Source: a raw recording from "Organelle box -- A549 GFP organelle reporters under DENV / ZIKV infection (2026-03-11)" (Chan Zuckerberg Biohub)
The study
Live A549 human lung adenocarcinoma cells, each well carrying one GFP-tagged organelle marker, were imaged in 3D every 6 hours on a spinning-disk confocal, uninfected or after dengue or Zika virus was added. The collection allows organelles and cell shape to be compared across these conditions.

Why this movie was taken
It is one field of an uninfected control, well B2, one of two uninfected wells (17 control fields with this marker; 9 dengue, 9 Zika). Left panel: GFP-tagged LAMP1, a lysosome marker, in grey. Right panel: the same field in label-free phase, one plane, reconstructed from brightfield. Four frames, at 0, 6, 12 and 18 h after the first; filming began a few hours after virus was added to the infected wells. 0.353 µm per pixel. GFP is a maximum projection that may not span the whole cell depth, shown with gamma 0.7 and fixed contrast; the brightest parts can saturate. There is no correction for bleaching, drift or focus. Cells can move, divide or detach unseen between frames. The field was not chosen for what it shows and may be uneventful.

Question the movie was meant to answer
In cells given no virus, what do the LAMP1 signal, cell shape and cell number do over 18 h, as a baseline for the infected wells?

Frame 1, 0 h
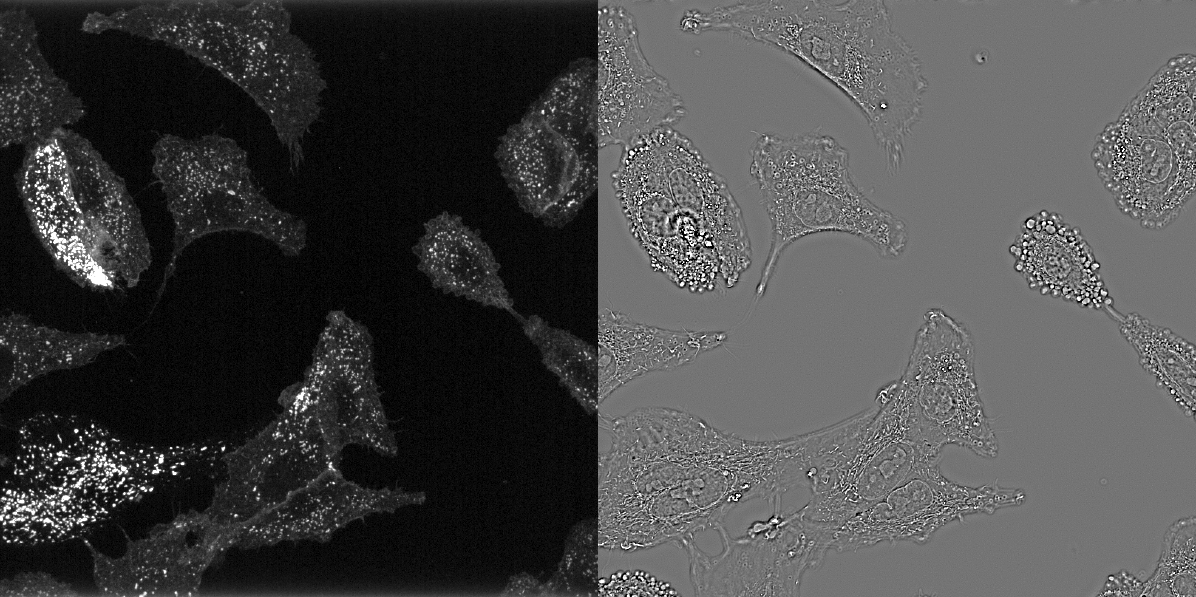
These A549 cells, an adherent lung carcinoma line, are uninfected and sparse enough to spread and crawl. LAMP1 is a glycosylated protein of the limiting membrane of late endosomes and lysosomes. From other work, it leaves the Golgi and reaches these organelles mainly by way of the plasma membrane and endocytosis, or directly (PMC13193097), and motors then carry lysosomes along microtubules, inward or outward according to nutrient and signalling state. Dengue and Zika enter through endosomes and remodel membranes, so this well shows how much lysosomes and cell shape vary without virus.

Most cells hold many small, scattered LAMP1 puncta plus a faint haze reaching their edges and thin filopodia, and brighter along some cell-cell borders, so some tagged protein is probably on the cell surface. Two cells carry far brighter puncta. The large one shows little surface haze and has puncta strung out toward its neighbours, as expected of transport along microtubules; its nuclear outline looks doubled, so it may be binucleate, folded or overlapped by another cell. The other, pressed against a dim partner, holds its lysosomes in a long band, densest at one end. This contrast could reflect expression level, lysosome load or delivery to lysosomes.

Several cells are spread with tapered tails, while others are ringed with rounded blebs. Blebbing is therefore present without virus, though one frame cannot separate stress from contractility or recent division.

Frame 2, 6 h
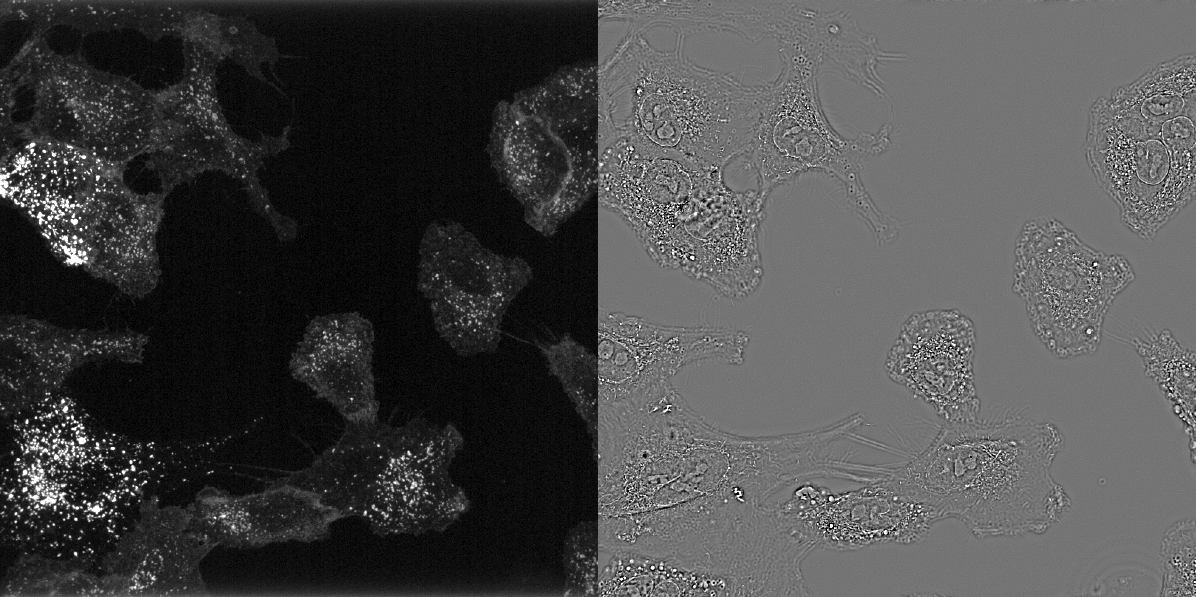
Without virus, the cells keep crawling, spreading and rearranging contacts. The cell ringed with blebs at 0 h, then tethered to a right-edge neighbour, is now flat and broad with only small bumps at its margin, and fine strands about 18 µm long still reach that neighbour. The bright-dim pair and the pair at upper right have also smoothed. Blebbing in these cells was therefore largely reversible, which argues against their dying and probably reflects cortical contractility or incomplete attachment. It has not reversed everywhere: the right-edge neighbour and a cell at the lower-left corner are blebbed in both frames. At upper left, cells have joined the bright-dim pair in a patch with gaps; six-hour spacing leaves some identities uncertain.

Much of the lower group has pulled away from the large bright cell, and fine strands, probably retraction fibres, span the gap. That cell keeps a thin process lined with small LAMP1 puncta, so the string seen earlier probably lay in its own extension, consistent with lysosomes on microtubule tracks. Its other lysosomes have rearranged, with a dense group now beside the nucleus, but they remain as widely spread overall, about 20 µm from their common centre in both frames. Both bright cells remain bright, so their high signal is a cell-to-cell difference lasting hours. No mitotic figure or clear death is captured.

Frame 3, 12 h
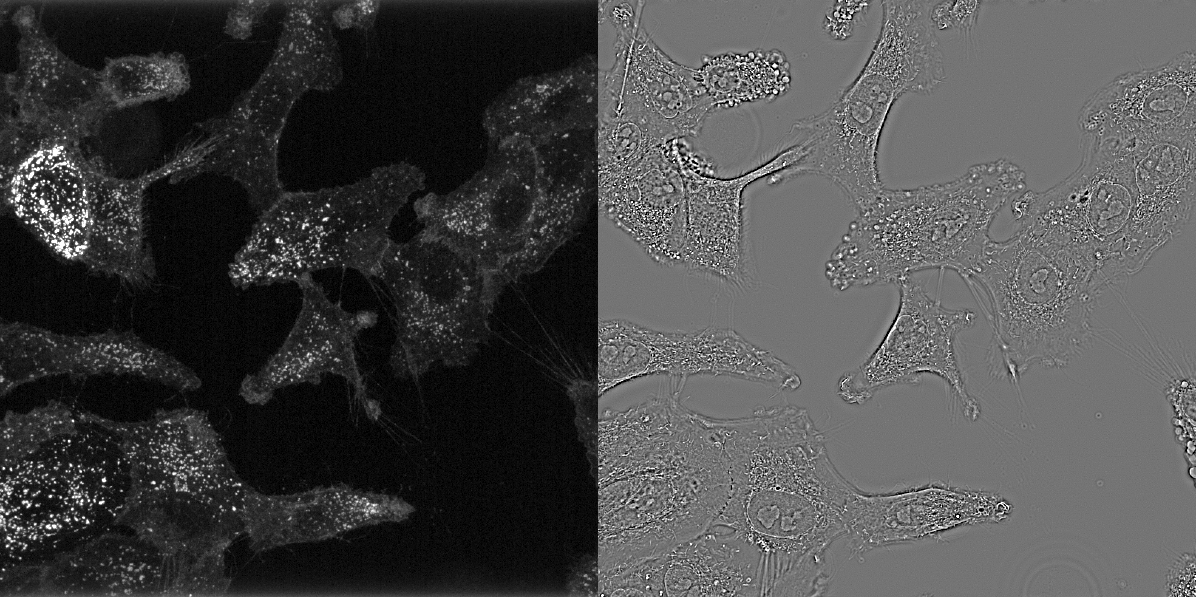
Without virus, the cells keep crawling and exchanging neighbours, and cells in the centre and at right now form a loose chain. A triangular cell trails fibres from its tips, and fibres about 35 µm long join the cell at the right edge to the chain, consistent with adhesive contacts left behind during retraction. Moves this large make many identities uncertain.

Lysosomes reposition as shape changes. The bright cell at upper left now rings its nucleus with them, and the merged cluster at its lower end has largely broken up, probably through microtubule transport and reshaping, although projection hides depth. At lower left, the large bright cell has shifted partly out of view and a neighbour now lies where its lysosome-lined process ran. Its puncta look sparser and far less saturated. The other bright cell keeps most of its saturation in the same frame, so dimming of the whole field cannot explain this alone; spreading, depth and the lost part of the cell could, and LAMP1 loss cannot be inferred.

Blebs now cover a compact cell at upper left, edge part of a lysosome-rich central cell, and persist on the right-edge cell, while most neighbours remain smooth. In a gap at upper left lies a smooth, round, faintly LAMP1-positive body about 20 µm across, without puncta and out of focus, perhaps a membrane blister or a rounded, detached cell. No mitotic figure or clear death is captured, and new arrivals make cell number an unreliable measure of growth.

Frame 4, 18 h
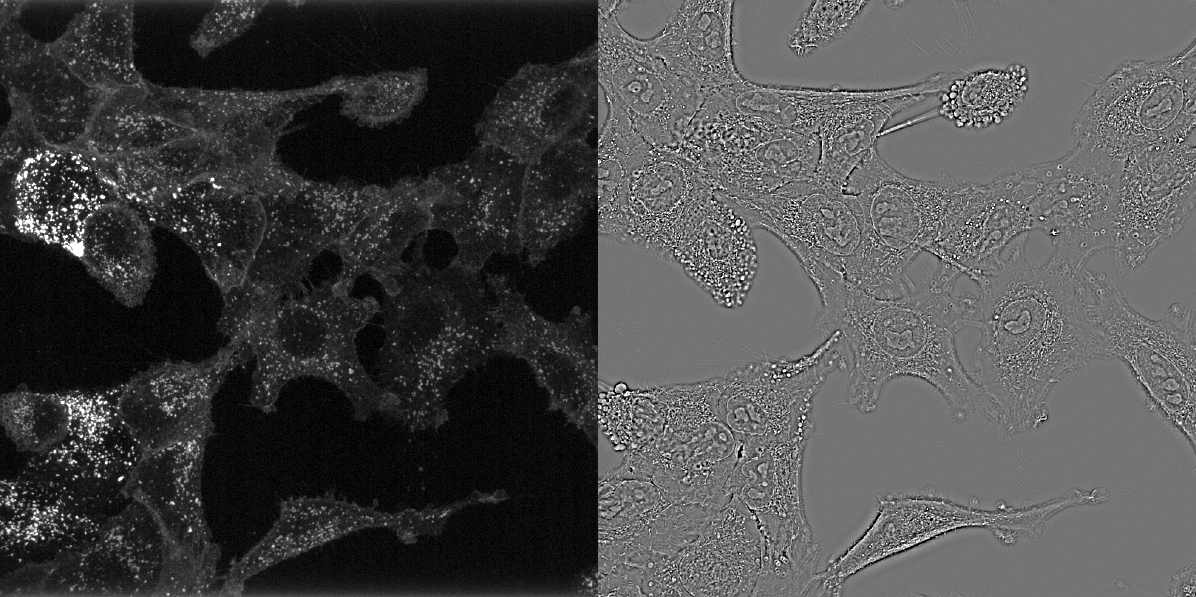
Without virus, the cells in this field have come together: the upper-left, central and right-hand cells now form a nearly continuous sheet with small gaps, and the lower-left group touches it through a narrow extension. LAMP1 haze is stronger along several cell-cell borders, as it already was between touching cells at 0 h, probably because surface-located tagged protein adds up where two membranes abut or overlap. By eye, about 27 nuclei are in view against about 18 at 0 h, but migration and unseen divisions cannot be separated; no mitotic figure or clear death is captured.

The bright upper-left cell still keeps its high signal, and its lysosomes now pack its edge, with a saturated cluster in the corner against a blebbed neighbour, probably its earlier dim partner. The same end held such a cluster at 0 and 6 h, so a lasting polarity may matter as much as squeezing by that neighbour. Lower left, bright lysosomes now form two groups beside two separate nuclei. They could belong to two cells, through division, arrival or separation of overlapping cells, so this is not simple recovery of the cell that looked sparse at 12 h. Puncta per cell area match 0 h, but the mean LAMP1 signal is about 17% lower and the brightest puncta are dimmer, perhaps through bleaching or spreading.

Blebs ring a compact cell at the top, still linked to the sheet by long processes. Mobile lysosomes and blebbing that comes and goes on some cells thus occur without virus.

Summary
LAMP1 marks the membrane of late endosomes and lysosomes, which motors carry along microtubules. In these uninfected A549 cells, lysosomes were rearranged while the cells crawled, changed shape and joined. At 0 h, sparse cells held scattered LAMP1 puncta and a faint, probably surface, haze. Two had much brighter puncta, and some compact cells were blebbed. By 6 h, a tethered blebbed cell and two pairs had smoothed, while other cells stayed blebbed. Much of the lower group had pulled away from the large bright cell, leaving strands that were probably retraction fibres. That cell's remaining process still held a row of lysosomes, as expected of transport on microtubules. By 12 h, the upper-left bright cell had lysosomes all around its nucleus, other cells formed a loose chain, and a dim round body of uncertain nature lay out of focus in one gap. By 18 h, much of the field was a nearly continuous sheet, the upper-left bright cell's lysosomes were packed toward its edge, and bright lysosomes at lower left lay in two groups beside two nuclei. No mitotic figure or clear death was captured.

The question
Partly. All four frames show LAMP1 as discrete puncta plus haze, with about 70 detected puncta per 1000 µm² of cell throughout and no collapse into one arrangement. The signal does drift: mean LAMP1 per cell area falls about 17% over 18 h, and by 14-24% in three other uninfected fields, with the brightest puncta falling more. Bleaching, spreading or real change could cause this, so a fall of that size in infected wells would not by itself show a viral effect. Brightness differs strongly between cells. Shape is highly variable: cells spread, taper, retract and bleb; blebbing reverses in several cells between 0 and 6 h but persists in others. Cells cover about 38% of the view at 0 h and 56% at 18 h, and nuclei counted by eye rise from about 18 to 27, but entry and unseen division cannot be separated. Neither crowding nor absence of death is general: in another field of this well, cover does not rise, and shrunken bodies with empty sacs, probably dying cells, appear by 6 h. Six-hour gaps, uncertain identities, saturation, projection and focus limit comparisons, and no infected field is compared here.

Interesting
1. At 0 h, the large cell with very bright puncta shows less surface haze than dim cells; the other bright cell does not, but similar bright-puncta, low-haze cells occur in the second control well. Tagged LAMP1 may reach or stay in lysosomes more efficiently there, or their lysosomes may be autofluorescent. The pattern is fairly clear, its cause a guess. Surface antibody labelling without permeabilisation, compared with total GFP, endogenous LAMP1 and an unlabelled control, would test it.

2. Blebs favour compact cells, and at 0 and 18 h such cells stay tethered by thin processes. Blebbing may accompany weak adhesion and high cortical contractility, for instance during detachment or respreading. The association is fairly clear but the cause is a guess. Imaging every minute with a myosin or ROCK inhibitor, plus annexin V to check for apoptosis, would separate the possibilities.

3. The upper-left bright cell carries a merged, saturated lysosome cluster at the same end at 0, 6 and 18 h, about 31, 18 and 21 µm², but scarcely at 12 h, when lysosomes surround the nucleus. A lasting polarity of the microtubules may re-form it, or crowding by the neighbour may. Repositioning is likely, its cause uncertain. Frequent 3D imaging with labelled microtubules, with and without nocodazole, would help.

